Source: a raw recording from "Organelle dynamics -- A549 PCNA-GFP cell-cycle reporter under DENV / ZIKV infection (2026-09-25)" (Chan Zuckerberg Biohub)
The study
Live human lung adenocarcinoma A549 cells, endogenously tagged with PCNA-GFP, were left uninfected or infected with Dengue or Zika virus at MOI 5 (70,000 cells seeded per well) and imaged in 3D on a light-sheet and label-free microscope. The collection records cell-cycle behaviour and cell appearance over time; 33 fields were filmed per condition.

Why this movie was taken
It is one uninfected control field, well C2, not chosen for what it shows and possibly uneventful. Left: PCNA-GFP fluorescence in white, a reporter of DNA replication foci in S phase. Right: label-free phase of the same field, one plane. 91 frames, 30 min apart, from 3 h to 48 h after the other wells were infected; this well received no virus. 0.227 µm per pixel; no clock or scale bar is visible. The fluorescence is a projection that may not span the whole cell depth, reduced in size, with fixed contrast and gamma 0.55, so the brightest parts can saturate. Bleaching, drift and focus are uncorrected. The record does not say whether every cell carries the tag. Fields of one well may overlap and are not independent replicates.

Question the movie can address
How do PCNA-GFP signal, cell division, movement and shape behave over about 45 h without infection?

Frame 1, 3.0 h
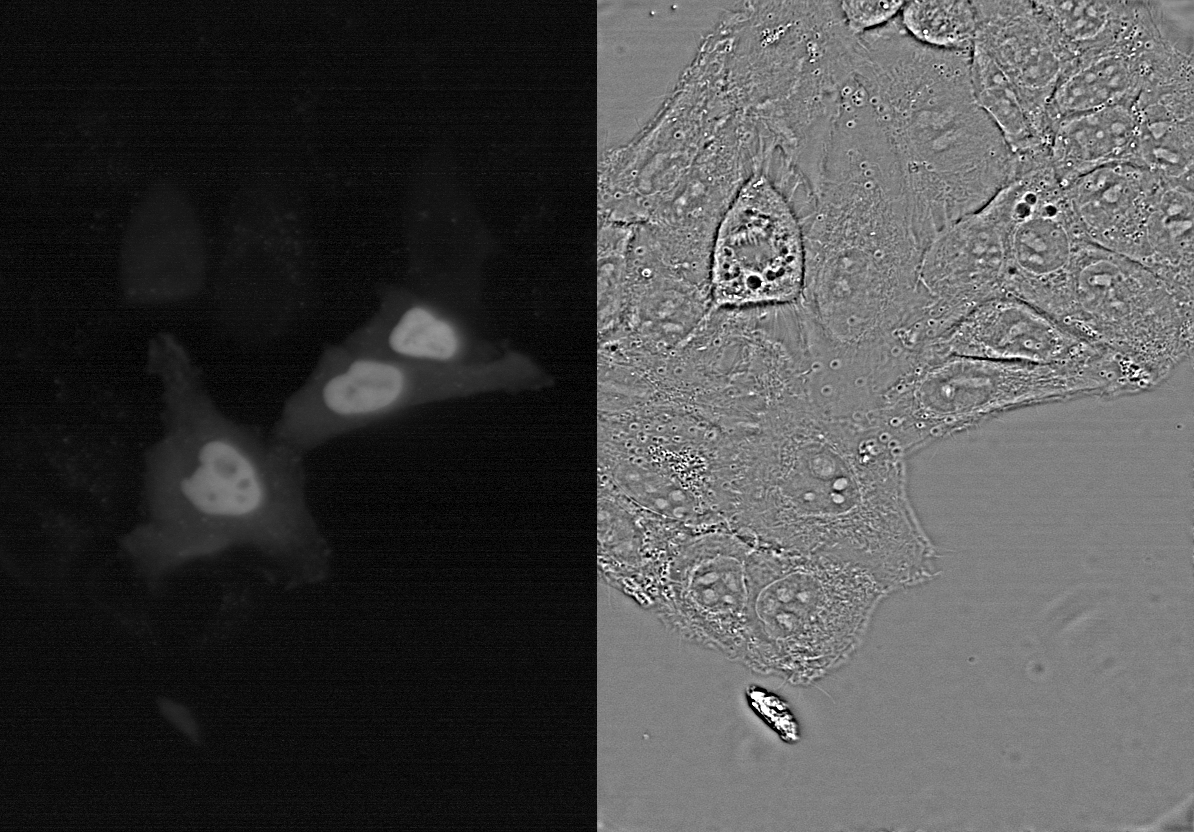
These A549 cells form a cohesive epithelial island that spreads over the substrate with one edge free, so they can divide, exchange neighbours and migrate into open space. The tagged protein, PCNA, is the ring-shaped clamp that encircles DNA and tethers the replicative polymerases. From other work, it is diffuse in the nucleus in G1 and G2, gathers into many fine foci in early S and fewer, larger ones in late S, and disperses through the cell when the nuclear envelope breaks down at mitosis. This uninfected field shows how those cycles, and cell shape, run without virus.

Only three cells here carry strong PCNA-GFP although phase reveals many more nuclei, so the tag is probably present or well expressed in only a minority; the unlabelled cells are not necessarily non-cycling. In all three, PCNA is concentrated in an intact interphase nucleus, with a weaker cytoplasmic pool that outlines the spread cell body. It is excluded from the nucleoli, which match the dense bodies seen in phase. No distinct foci are resolved, which fits G1 or G2, though fine early-S foci could be blurred out. Most neighbours are flat and spread. One unlabelled, vesicle-filled cell has pulled in and thickened, leaving retraction fibres, and holds a bar of dense material at its centre, so it is probably in mitosis with its chromosomes lined up. Two compact cells touching at the island's top could be new daughters, but one frame cannot settle that.

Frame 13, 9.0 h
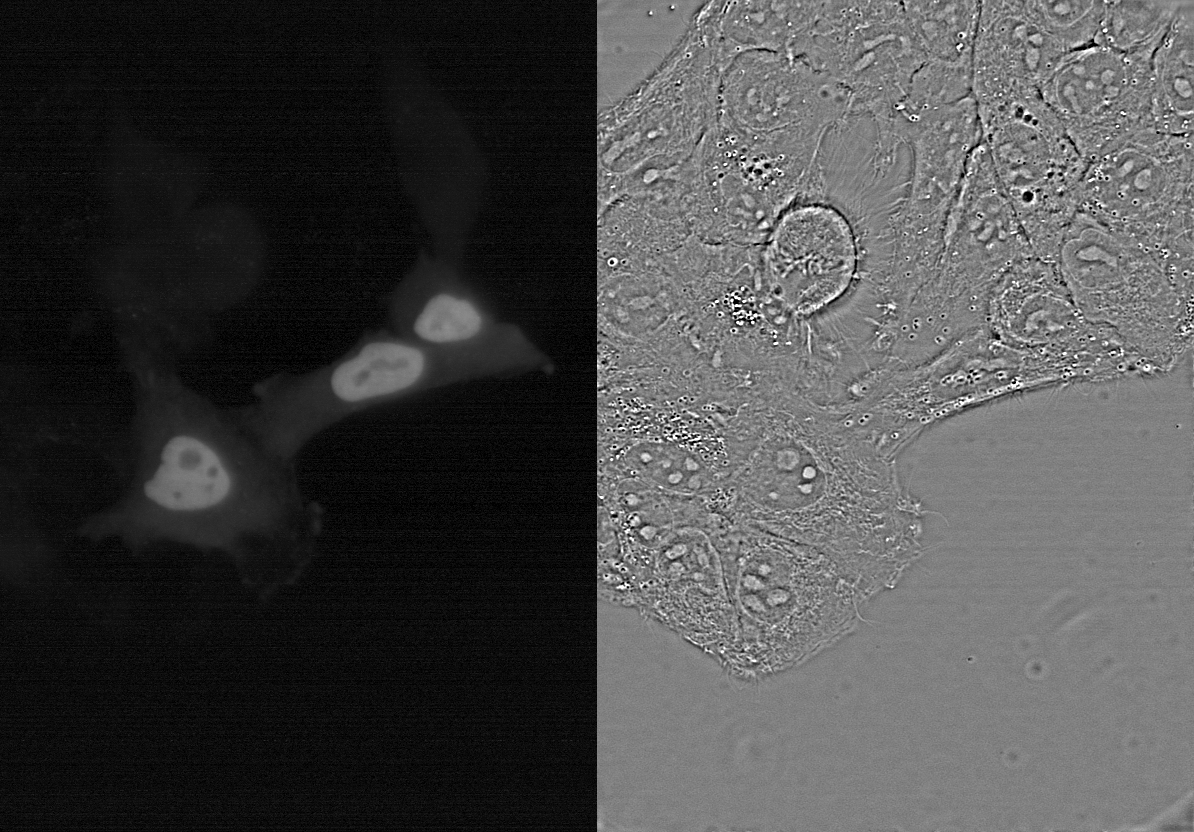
Cells throughout this island are dividing, and one has just entered mitosis. Between 8.5 and 9 h, a flat cell in the middle of the sheet rounded up, leaving fine retraction fibres that anchor it to the substrate, with an irregular band at its centre that is probably its condensed, aligning chromosomes. A very weak glow fills its whole body. The same cell shows little or no nuclear PCNA-GFP while still flat, so the glow is probably autofluorescence concentrated by rounding and cannot report nuclear-envelope breakdown.

Three other divisions came first. The vesicle-filled cell had become flat by 3.5 h, with its vesicles in two separate clusters that persist, as if shared between daughters. A broad cell near the island's top pulled in at 6 h, was a pair of compact cells by 6.5 h and had re-spread by 7 h. Another cell there was pinching in two at 7.5 h. The compact pair at the top at 3 h had also largely spread by 4 h, fitting new daughters. Rounding and re-spreading each take about an hour or less.

The three bright cells stay in interphase. None forms resolvable replication foci, so G1 or G2 remains likely, with unresolved S phase possible. The middle nucleus enlarges modestly, probably through interphase growth, flattening or both.

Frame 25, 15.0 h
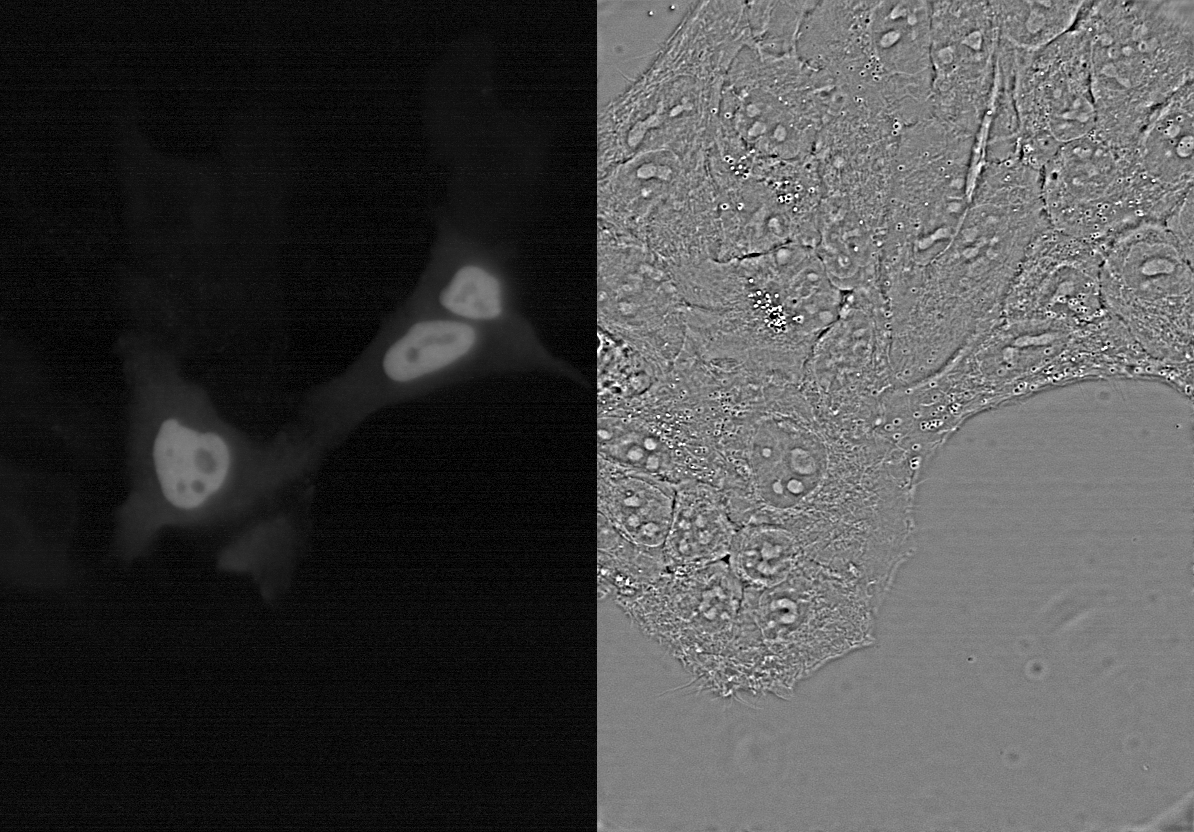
Division is now adding cells throughout this uninfected sheet. The mid-sheet mitotic cell had cleaved into two blebbing daughters by 9.5 h, and they had flattened with new nuclei by 10 h. Two neighbours at the island's lower tip followed: one rounded at 10 h and was already two cells by 10.5 h, and the other rounded at 13 h, with a bar probably marking a metaphase plate, and had flattened by 13.5 h, leaving two small nuclei by 14 h. A weakly fluorescent cell higher up rounded at 10.5 h and became a compact pair by 11 h. Full rounding shows in only one half-hourly frame each time, presumably a brief contraction that gives the spindle room before daughters re-adhere.

The faint glow of these dividing cells never concentrates in their daughters' nuclei even after flattening, which again points to autofluorescence rather than released PCNA.

The three bright cells remain undivided, without visible foci, so their phase stays unresolved. The lower nucleus turns and its main nucleolus enlarges, perhaps through fusion or growth, while the other two nuclei move together away from it, probably carried by cell migration.

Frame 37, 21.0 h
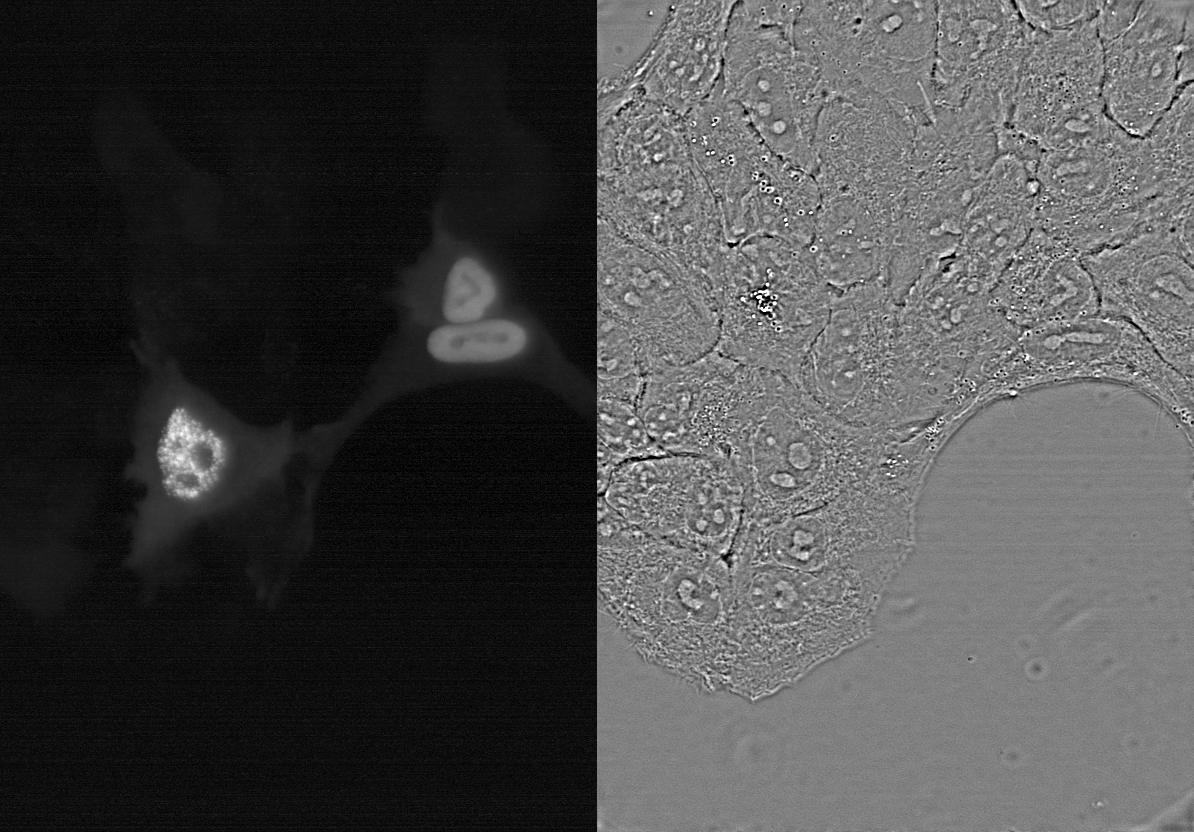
The lower PCNA-GFP cell is now replicating its DNA. Its nuclear PCNA brightens slowly while still even, by roughly a quarter from 15 to 20 h, as if the clamp were being built up before S phase. Fine, sparse foci appear at 20 h, and by 20.5 h many bright foci pack the nucleus, sparing the nucleoli. Such a fast change favours existing clamps loading onto DNA at clustered forks. The gaps between foci, however, stay about as bright as the nucleus's darker parts were before, so draining of the soluble pool is not actually seen; blurred light from foci above and below may fill them. The speed fits S-phase entry, making G1 the likelier earlier state.

Because foci can clearly be resolved here, the even PCNA in the other two nuclei now argues more strongly for G1 or G2. Their cells keep migrating. The middle nucleus turns parallel to the concave free edge, and the process stretching toward the replicating cell thins, probably under tension.

In the unlabelled sheet, a cell rounds on retraction fibres at 18 h around an irregular band, probably its chromosomes, and is separating at 18.5 h; a neighbour thickens at 19 h. A lens-shaped mid-sheet cell thickens at 20 h and flattens within the hour, a probable mitosis too, though I cannot resolve its chromosomes clearly.

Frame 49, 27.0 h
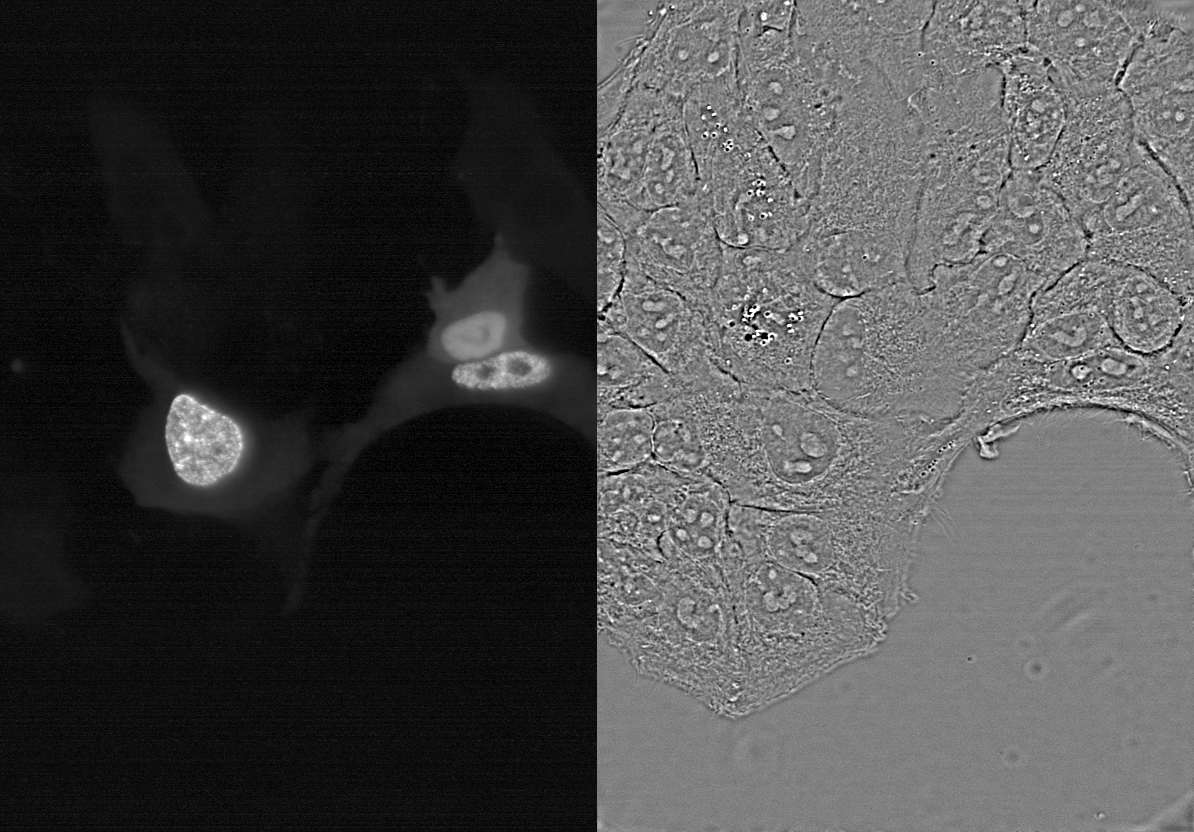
A second PCNA-GFP cell has now entered S phase. The middle nucleus stays even through 24.5 h, shows a few fine foci at 25 h and fills with bright, clustered foci by 25.5 h, repeating the lower cell's sequence five hours later. In this nucleus the gaps between foci do darken, which supports abrupt loading of soluble clamps at S-phase onset, with even PCNA before it marking G1. If so, this cell spent over 21 h in G1, although unresolved early foci could make that estimate too long.

The lower cell is progressing through S phase. Its coarse early clusters give way to a finer, denser pattern by 23–25 h as the nucleus enlarges, then bright spots and a rim become prominent by 27 h. In other cells, this shift marks replication moving into later-firing heterochromatin at the nuclear periphery and around nucleoli. The upper nucleus remains even, so neighbouring cells are not synchronised.

Unlabelled cells keep dividing. One mid-island pulls in at 23 h and is two cells on retraction fibres by 23.5 h. A large cell at the top thickens at 25.5 h, is a blebbing pair at 26 h and has largely flattened by 27 h, as daughters re-spread after mitosis.

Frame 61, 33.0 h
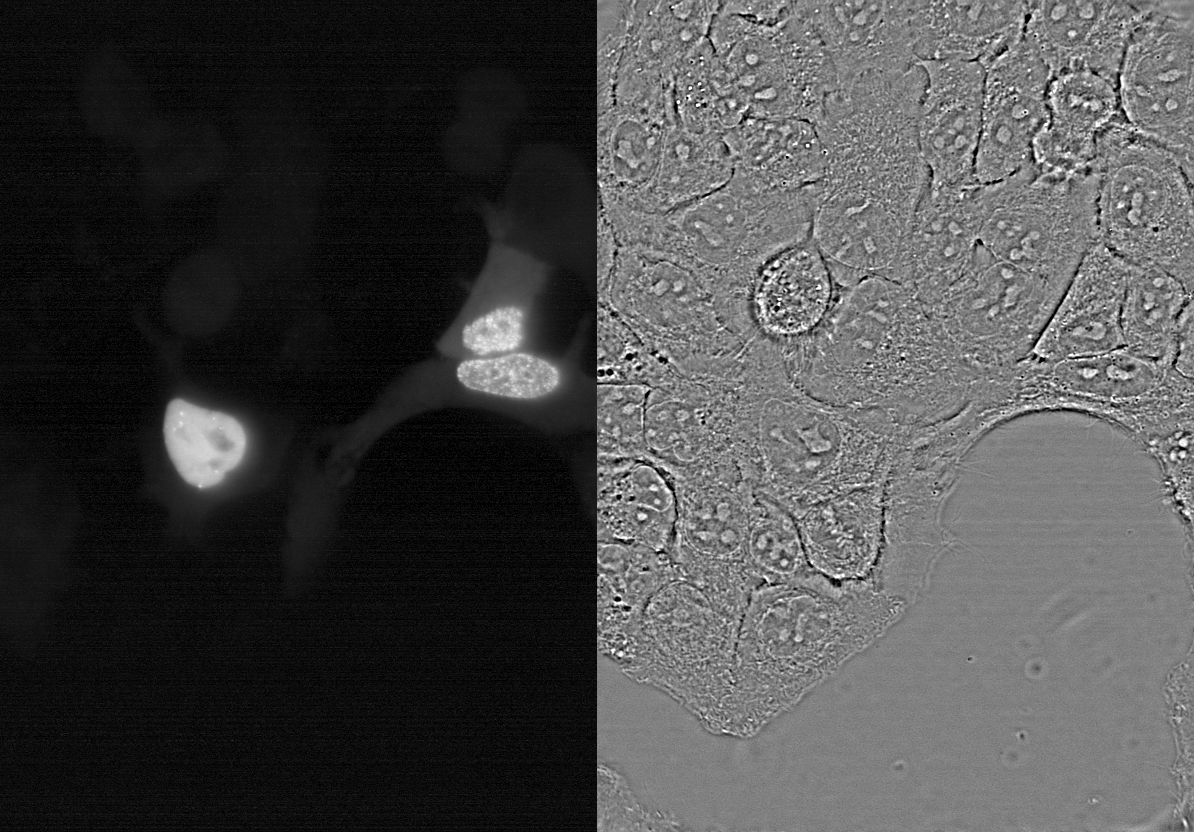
The lower PCNA-GFP cell has finished replicating its DNA and probably entered G2. Its nuclear rim and fine pattern give way to larger foci by 31 h, then isolated bright clusters that are still strong at 32.5 h, as expected of late-firing heterochromatin. Only half an hour later, at 33 h, PCNA is almost even with a few small spots left, so most clamps have been unloaded abruptly into the soluble nuclear pool. The nucleus stays intact, arguing against mitosis. Visible S phase lasted about 13 h.

The upper nucleus enters S phase between 28.5 and 29 h, with coarse clusters that fill in later, while the middle nucleus enlarges and its foci become finer and denser. All three cells thus repeat the same early sequence, unsynchronised.

Unlabelled cells keep dividing: at 30 h one rounds at the lower tip with a probable metaphase plate, and another is separating two parallel bars of chromosomes, apparently in anaphase. A third thickens near the top at 30.5 h and becomes smaller cells by 31 h. By 33 h a mid-sheet cell, probably the vesicle-rich one, has rounded and a pair has formed higher up. The rounded cell glows faintly and evenly, supporting autofluorescence made more visible by rounding.

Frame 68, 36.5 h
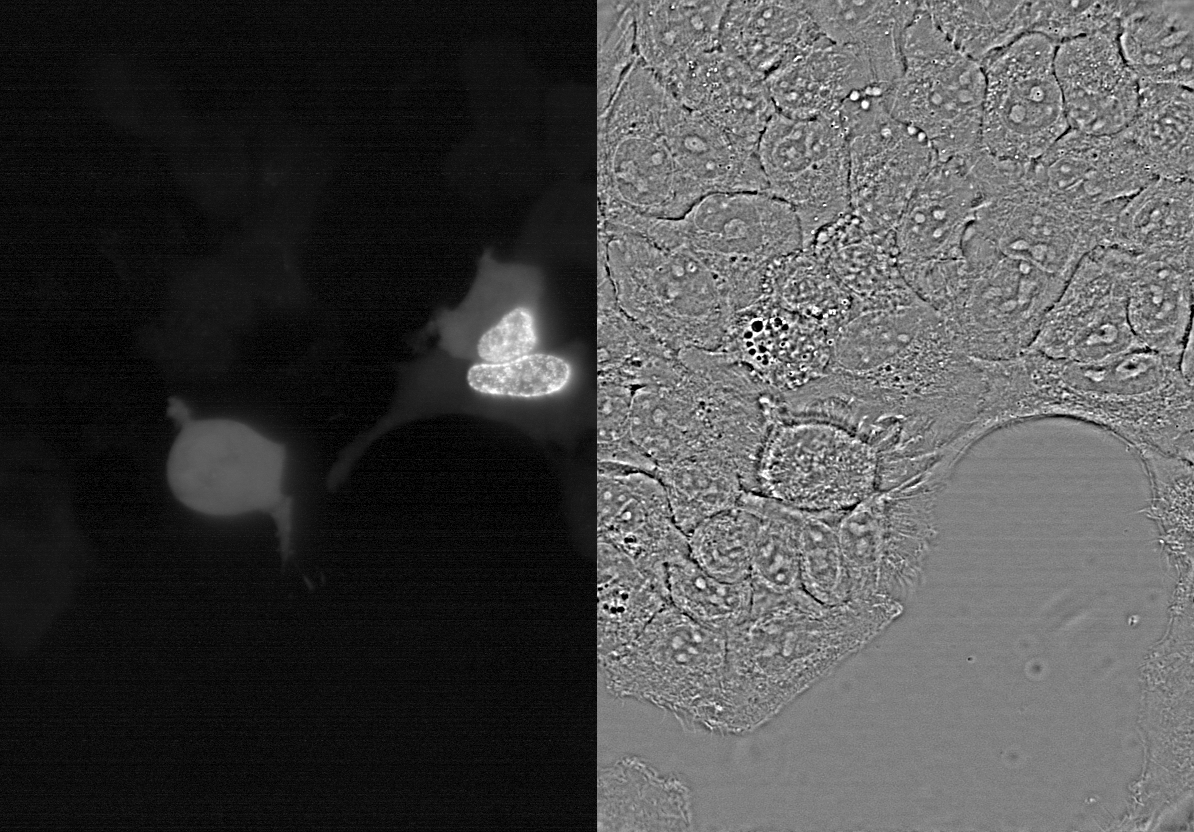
The lower PCNA-GFP cell has entered mitosis. Its last replication spots are gone by about 33.5–34 h, and PCNA stays even around intact nucleoli until 36 h, marking a G2 of roughly 2–3 h. The nucleus rounds up by 36 h. By 36.5 h the cell has rounded on retraction fibres and PCNA fills it evenly, with no nuclear boundary or nucleolar gaps. The nuclear envelope has thus broken down, and the dimmer signal probably reflects dilution of the nuclear pool into the whole cell, exaggerated if the projection misses part of the rounded body. This release is far stronger than the faint glow of other rounded cells.

The middle nucleus gains a PCNA-rich rim and clusters around its nucleoli, suggesting later S phase; the upper nucleus becomes finer and denser, with a rim emerging. The middle cell also retracts its long process.

The vesicle-rich cell stays round from 33 to 35 h, much longer than earlier mitoses, with a dark band across its faint glow where chromosomes lie on a plate. It has divided by 35.5 h and re-spreads by 36 h, so anaphase was probably delayed. A flat neighbour shows condensing chromosomes at 35 h, is round at 35.5 h and is two blebbing cells by 36 h. Others round or form pairs asynchronously.

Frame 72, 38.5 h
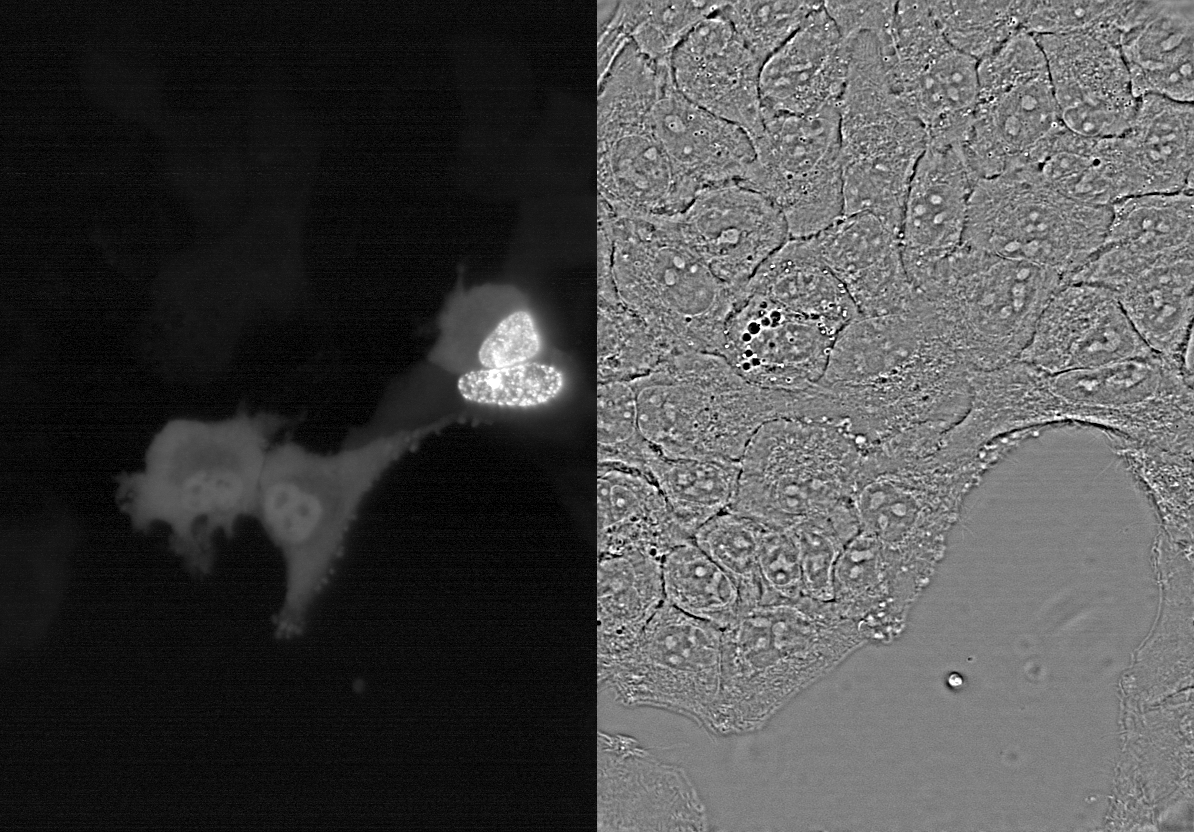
The lower PCNA-GFP cell has divided, and its daughters are rebuilding nuclei and returning to the sheet. Two round daughters are separate by 37 h, so envelope breakdown to cleavage took at most about an hour. PCNA fills both bodies at first. By 37.5 h the daughter nearer the free edge has a nucleus with dark nucleolar gaps, and its sister's becomes clear by 38–38.5 h. Nuclear envelopes have therefore re-formed and PCNA is being re-imported, though enrichment is still weak. No foci appear, as expected of early G1. This rapid nuclear recovery supports attributing the faint, never-enriched glow of other dividing cells to autofluorescence.

The edge daughter spreads into a long wedge along the free margin, with small blebs that become less prominent, probably as its cortex re-attaches to the membrane.

The middle nucleus now carries coarser, more separate foci and a beaded rim, consistent with late S phase about 13 h after onset. The upper nucleus keeps dense foci, with brighter spots emerging; the brightest patch between them may be partly projected overlap.

